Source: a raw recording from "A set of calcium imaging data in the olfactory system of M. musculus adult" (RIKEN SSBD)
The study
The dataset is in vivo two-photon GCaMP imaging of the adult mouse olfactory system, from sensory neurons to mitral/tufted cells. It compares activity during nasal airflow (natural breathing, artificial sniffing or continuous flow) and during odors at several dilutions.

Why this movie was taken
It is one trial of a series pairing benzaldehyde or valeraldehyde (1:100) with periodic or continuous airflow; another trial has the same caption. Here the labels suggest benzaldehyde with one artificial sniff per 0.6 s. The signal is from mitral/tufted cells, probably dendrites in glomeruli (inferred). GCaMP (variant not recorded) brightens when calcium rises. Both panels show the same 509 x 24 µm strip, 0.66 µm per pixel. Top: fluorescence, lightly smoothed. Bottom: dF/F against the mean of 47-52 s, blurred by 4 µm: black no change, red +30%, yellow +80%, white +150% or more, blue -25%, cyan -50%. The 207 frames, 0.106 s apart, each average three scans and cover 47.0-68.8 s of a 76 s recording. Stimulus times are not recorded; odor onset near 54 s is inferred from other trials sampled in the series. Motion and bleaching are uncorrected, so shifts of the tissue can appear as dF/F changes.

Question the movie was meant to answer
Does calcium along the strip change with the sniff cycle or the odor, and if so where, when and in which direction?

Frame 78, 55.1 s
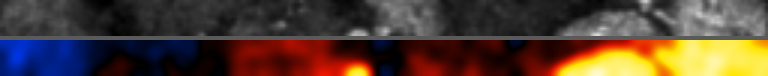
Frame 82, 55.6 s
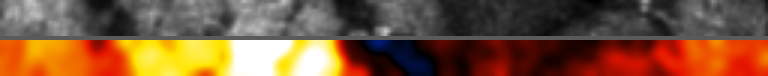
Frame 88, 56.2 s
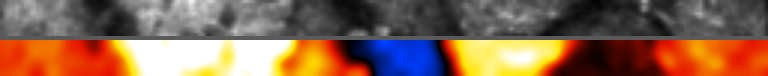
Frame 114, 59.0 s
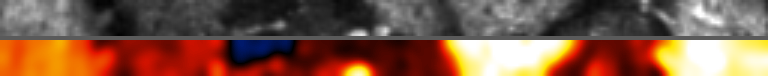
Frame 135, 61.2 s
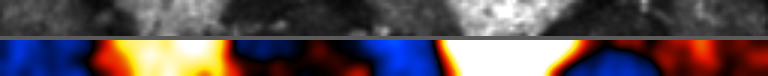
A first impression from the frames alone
The arched glomerulus moves from first to last in the sniff cycle after odor, while its airflow-driven neighbours keep their timing. Seen: during odor the arched glomerulus peaks about 0.1 s before the opposite-end and middle glomeruli (60.0 and 60.5 s). After the probable odor end it peaks nearly 0.2 s after the opposite-end one and about 0.2-0.3 s after the middle one (67.8 versus 68.1 s). The opposite-end glomerulus moves by only about 0.1 s against the middle one, so the arched one does most of the shifting, by about half a 0.6 s cycle. My notes record the same switch in the repeat trial. Established: higher odor concentration usually shortens response latency within a sniff. Inference: residual odor at low effective concentration, or changed inhibition, delays this channel. A half-cycle shift is large for a simple concentration effect and would change an order-based code.

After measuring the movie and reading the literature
Smell unit flips its sniff timing after odor
In both benzaldehyde trials from one mouse-brain field, one smell-processing unit kept brightening once per sniff after the odor ended but at nearly the opposite moment of the sniff, two other units also jumped, and the cause is untested.

What is missing comes first: there is no odor trace, airflow trace or sensory-input recording, so the cause is untested, and all data are from one field.

Each glomerulus here brightens once per artificial sniff. The first reader said that the arched one goes from leading to trailing when benzaldehyde ends. That is confirmed in 2 of 2 benzaldehyde trials. Its rise precedes the middle glomerulus's in 8 of 8 odor sniffs per trial, by about 100 ms, and follows it in 11 of 11 later sniffs per trial, by about 240-250 ms, without overlap. Sine fits agree, with errors of 4-7 ms. The jump takes one or two sniffs.

Could processing create it? The movie averages three scans per frame and omits the start and end of the recording. A simulated fixed-latency signal sampled this way moves by at most 4 ms. Every sub-block of the arch shows the shift, with or without background subtraction, and phase maps show a sharp border. What happens after 68.8 s is unseen.

The claim needs narrowing. Two other glomeruli shift by about 230 and 150 ms, the right one by 55 and the opposite-end one by 17-33. The arched unit shifts most but not alone. The opposite-end unit also follows benzaldehyde pulses in continuous flow, so it is not purely airflow-driven. Delay of 350 ms and advance of 250 ms are the same phase; only the one longer interval at the jump favors delay.

The switch is absent in 2 of 2 valeraldehyde trials, and there is no late rhythm in the continuous-flow benzaldehyde trial, though the level stays raised. It therefore needs a benzaldehyde after-effect plus sniff pulses.

The cause is inference. Residual benzaldehyde driving these units later, with suppression of the arched unit at full strength, is my leading account at about 45%. One measurement goes against it: as the after-effect fades, the arched unit and L2 drift earlier, not later as a falling dose predicts; only M2 drifts later. That raises a central off-response to about 30%. An odor waveform inverted by clean-air pulses, about 20%, is weakened by unequal shifts and by the near-fixed timing of two benzaldehyde-following units.

The likely source paper could not be read. The nearest paper that I opened, PMC13066794, reports persistent inverted off-responses in mouse bulb as activity level. What may be new is that the post-odor state appears as sniff phase. I score this as a new case of a known kind.

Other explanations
1) Reversed odor waveform in the nose (about 20%): clean-air pulses dilute residual odor, which builds up between pulses. For: three units move by about a quarter to over half a cycle. Against: shifts unequal (+350, +230, +150 ms); only 3 of the 5 large units that follow benzaldehyde pulses in continuous flow (arched, L2, M2; not L1, R) move this way, though L1 and R had a baseline airflow rhythm to return to. Needs an intranasal odor trace.
2) Central off-response or rebound gated by airflow (about 30%): for, undershoot then rebound at offset, tonic rise in continuous flow, and phase drift unlike a falling dose. In valeraldehyde trials R also has a trough and enlarged rhythm, but returns near its airflow phase, so no reversal there. Against: residual odor explains the tonic rise equally; no input recording.
3) Motion, bleaching, bleed-through, indicator decay, scan averaging or clock slip (under 2%): phase maps, sub-blocks and rise times exclude them.
4) Plain return to airflow drive (under 5%): fits R, not the arched unit (baseline -40, after +250 ms).
5) Pump change at offset: not supported, as M1 keeps time and valeraldehyde trials lack the switch.

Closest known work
NEAREST: PMC13066794 (opened, passages): mouse bulb off-responses are persistent, odor-specific and anticorrelated with on-responses, with rebound after suppression. Same: lasting post-odor state. Differs, and what is left as new: that work concerns activity level; here the post-odor state appears as a switched sniff phase, seen in one field, 2 of 2 trials.
PMC4672005 (opened, passages): mitral/tufted temporal profiles change similarly with concentration and adaptation. Differs: no half-cycle post-odor switch in passages read.
PMC5890244 (opened, passages): higher dose can attenuate or reverse excitation seen at lower dose. Differs: no post-odor period.
PMC8059884 (opened, passages): varied inhalation-linked latencies, slow return after offset, dose-dependent adaptation. Differs: no reversal in passages read.
PMC6397952 (opened, passages): cells signalling concentration steps in spike count. Differs: not phase after odor.
PMC6597857 (opened, passages): artificial inhalation, diverse latencies, in odor only.
PMC3027679 (opened, passages): flow rate reshapes odor response; no offset switch found.
PMC10957668 (opened, passages): mitral and tufted cells fire at different respiratory phases.
PMC5179112 (not opened): respiration gating, abstract only.

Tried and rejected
Clock slip (M1 within 10 ms in benzaldehyde trials; 10-24 ms in valeraldehyde). Bleed or motion (phase maps; five sub-blocks and background subtraction). Sine-fit or indicator-decay artefact (rise times sniff by sniff; folded waveforms). Scan averaging and sampling: a simulated constant-latency signal moves at most 4 ms between windows. Generic offset effect (valeraldehyde). Intrinsic oscillation (continuous flow). Arched unit alone shifting: rejected. L1 as purely airflow-driven: rejected (amplitude 21 to benzaldehyde pulses in continuous flow). Not possible here: unaveraged scans, measured airflow, odor trace, dilution series.

